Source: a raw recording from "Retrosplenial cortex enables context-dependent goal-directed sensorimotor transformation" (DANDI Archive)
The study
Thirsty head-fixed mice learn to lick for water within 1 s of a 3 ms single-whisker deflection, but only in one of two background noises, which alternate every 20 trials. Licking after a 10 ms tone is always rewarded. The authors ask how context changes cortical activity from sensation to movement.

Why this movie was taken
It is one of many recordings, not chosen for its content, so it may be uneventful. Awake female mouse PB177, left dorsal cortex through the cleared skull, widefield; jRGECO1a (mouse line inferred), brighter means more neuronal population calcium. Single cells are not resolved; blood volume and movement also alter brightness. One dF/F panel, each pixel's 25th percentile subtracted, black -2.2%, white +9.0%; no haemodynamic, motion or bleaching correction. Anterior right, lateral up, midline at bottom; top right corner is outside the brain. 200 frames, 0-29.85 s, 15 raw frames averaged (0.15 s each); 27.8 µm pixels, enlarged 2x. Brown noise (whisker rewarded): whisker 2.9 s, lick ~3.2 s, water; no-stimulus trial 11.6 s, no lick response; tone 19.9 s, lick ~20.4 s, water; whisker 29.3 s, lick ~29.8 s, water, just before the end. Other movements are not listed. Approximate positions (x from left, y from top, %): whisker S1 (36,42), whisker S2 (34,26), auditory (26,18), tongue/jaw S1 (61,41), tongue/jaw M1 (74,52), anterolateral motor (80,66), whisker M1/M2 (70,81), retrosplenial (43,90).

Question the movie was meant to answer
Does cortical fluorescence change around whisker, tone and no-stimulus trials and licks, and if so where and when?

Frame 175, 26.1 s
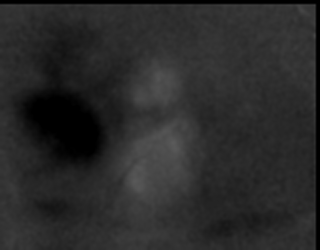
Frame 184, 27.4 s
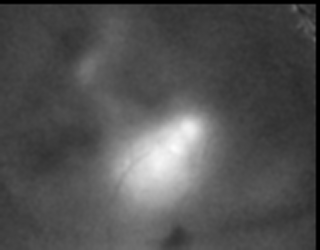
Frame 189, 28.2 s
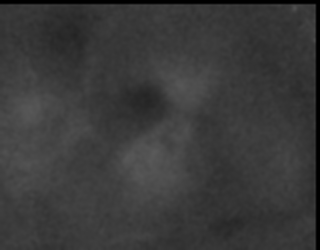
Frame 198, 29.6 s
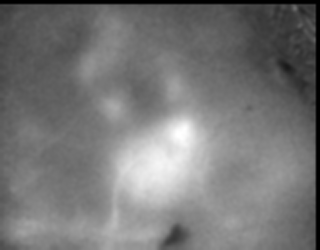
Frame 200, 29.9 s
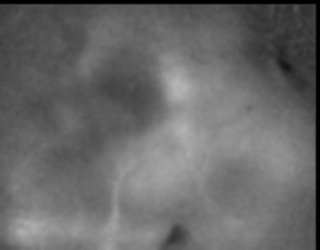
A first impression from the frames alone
A compact, long-lasting silence of visual cortex switches on after one limb burst and ends just as the next begins. Seen: presumed visual cortex goes from mildly active to below the -2.2% display floor within about 0.3 s. It holds a smooth oval shape, widens about 2.5-fold over roughly 0.75 s, then starts to shrink one frame before limb S1 rises and is back above baseline by 27.4 s. It is the deepest and longest local dip in the clip; shorter dips occur at 12.3-12.6 and 18.6-19.4 s. Established: movement and arousal change membrane potential in mouse visual cortex, and local down states can occur in wakefulness. Inference: neurons of one area may enter a shared off period that recruits neighbours and is ended by an arousal signal. A second-long, area-bounded off period in a working animal is not explained by the task.

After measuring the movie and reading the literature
Visual cortex briefly dims as one patch
In five half-minute clips from three awake mice, the visual area at the back of the cortex dimmed on its own 11 times, three of them for about a second; the cause is unknown, and no such patch was seen in the one clip from a mouse whose marker does not report nerve-cell activity.

The tests that would show silenced neurons (spikes, eye video, unclipped signal, same-mouse blood correction) cannot be run here, and the one testable part of the story, that movement ends the dip, came out null for isolated dips.

What is seen is solid. Between trials the territory behind whisker cortex, visual by position, goes dark. The signal falls from +2.5% at 25.35 s to below -1.7% at 26.1 s, most steeply within about 0.3 s, stays at the display floor until 27.0 s and is positive at 27.45 s. The floor-level area grows 2.5-fold, but clipping hides whether the patch spread or only deepened. Whisker and limb cortex barely change, auditory and retrosplenial cortex dip weakly, and an orofacial patch is brighter. Frame averaging and baseline subtraction cannot make such a dip; clipping only hardens its edge.

It is not a one-off, but the clean case is a minority. Of 25 visual dips in five jRGECO1a clips from three mice, 11 were isolated and 14 shared with other areas. Isolated ones occur in all five clips; only three last about a second, one in each mouse. Other tiles dip alone too: orofacial 8 of 28, retrosplenial 10 of 36, anterior motor 0 of 16. The single tdTomato clip shows only cortex-wide drifts, vessels and edge motion, with a strongest dark contrast of -0.51 against -1.74 to -2.31 and a fastest 0.3-s visual fall of 0.71% against 2.9-4.0%. It is one clip from another mouse that did not lick, so blood is made unlikely, not excluded.

The best reading is a real, area-sized fall in neuronal activity, roughly matching the region that brightens as a unit in the same clip (Dice 0.68-0.74). That fits the low phase of ordinary fluctuation. The signal's skew changes sign between clips, so a separate off state is not evident. A blink, eye movement or active suppression remains open.

Visual cortex starts to fall before and during the first limb burst, not after it. Across all dips, ends coincided with limb onsets in 11 of 23 against 5.6 expected (p 0.011), but this varied with threshold and isolated dips showed 3 of 10 against 2.5.

The source-paper passages I found do not describe such dips. The nearest paper opened reports averaged, retrosplenial-led deactivation around ripples in awake mice; 5-Hz hyperpolarising bouts and local sleep are also known. What is left is single-event, sometimes second-long visual dimming during a task: a new case of a known kind.

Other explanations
(a) Strict sleep-like local off period, about 15%; a sub-case of the best explanation. For: abrupt, area-sized, up to 1.2 s in visual and 1.35 s in orofacial cortex. Against: no spikes, LFP or pupil; depth clipped; no consistent low-state skew; arousal ending null for isolated dips.
(b) Loss of visual drive or active suppression (blink, eye movement, whisking, grooming, sound), about 35%; overlaps with the best explanation. For: restricted to visual cortex with a brighter orofacial patch in the main dip. Against: the orofacial signal is not consistently raised in the 11 isolated dips (means -0.57 to +3.35) and other areas also dip alone. Untested: no eye video.
(c) Blood absorption after the visual activity at 23.7-25.4 s, about 15% as main cause. For: no correction; a bright period preceded it. Against: over 2.5% in 0.3 s, whereas the tdTomato clip's largest 0.3-s visual fall is 0.71% and its changes are cortex-wide with vessel lines. One control clip, another mouse.
(d) Motion, shadow or display, under 5%: quiet corner, no edge pattern, neighbours little affected. Clipping sharpens the edge only.

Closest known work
Nearest: PMC9876570 (opened, passages): awake mice, widefield voltage; cortical deactivation around hippocampal ripples, V1 included, retrosplenial strongest. Same: deactivation in wake. Differs: event averages, about 200 ms, retrosplenial-led. Left as new: 11 single-event visual dips without other sampled areas below -1%, 3 of them about 1 s, in task clips.
PMC6510533 (opened, passages): large ongoing fluctuations persist during a task; monocular V1 less bilateral. Differs: no discrete dips in the passages read.
PMC12894671 (opened, passages): spontaneous 5-Hz bouts in V1 (median about 0.5 s) with population hyperpolarisation. Differs: oscillatory, retrosplenial cortex joins.
PMC12632314 (opened, passages) and PMC5891895 (opened, passages): cite local sleep in awake rats (Vyazovskiy 2011) and humans. Differs: prolonged wake, electrodes or EEG; the former induces off periods.
PMC12119086 (opened, passages): GFP changes of about 1% in V1, supporting blood as a contaminant.
Search only: PMC5550430, PMC11136495.

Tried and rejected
Censored Gaussian fits: unstable, discarded. Link of dip start to limb offset: null. Link of isolated dip end to limb onset: null, 3 of 10 against 2.5 expected; the earlier pooled p 0.011 mixed in shared dips and depended on threshold. A distinct low state by skew: no consistent sign. Orofacial rise during isolated dips: inconsistent. Counting dips below -1.3% in the control: no test, since its floor is -0.9%; replaced by residual, contrast and rate measures. Zero-lag visual-limb correlation is positive in all five jRGECO1a clips (0.23-0.71), so general opposition was rejected. First shuffle run returned nothing and was repeated.

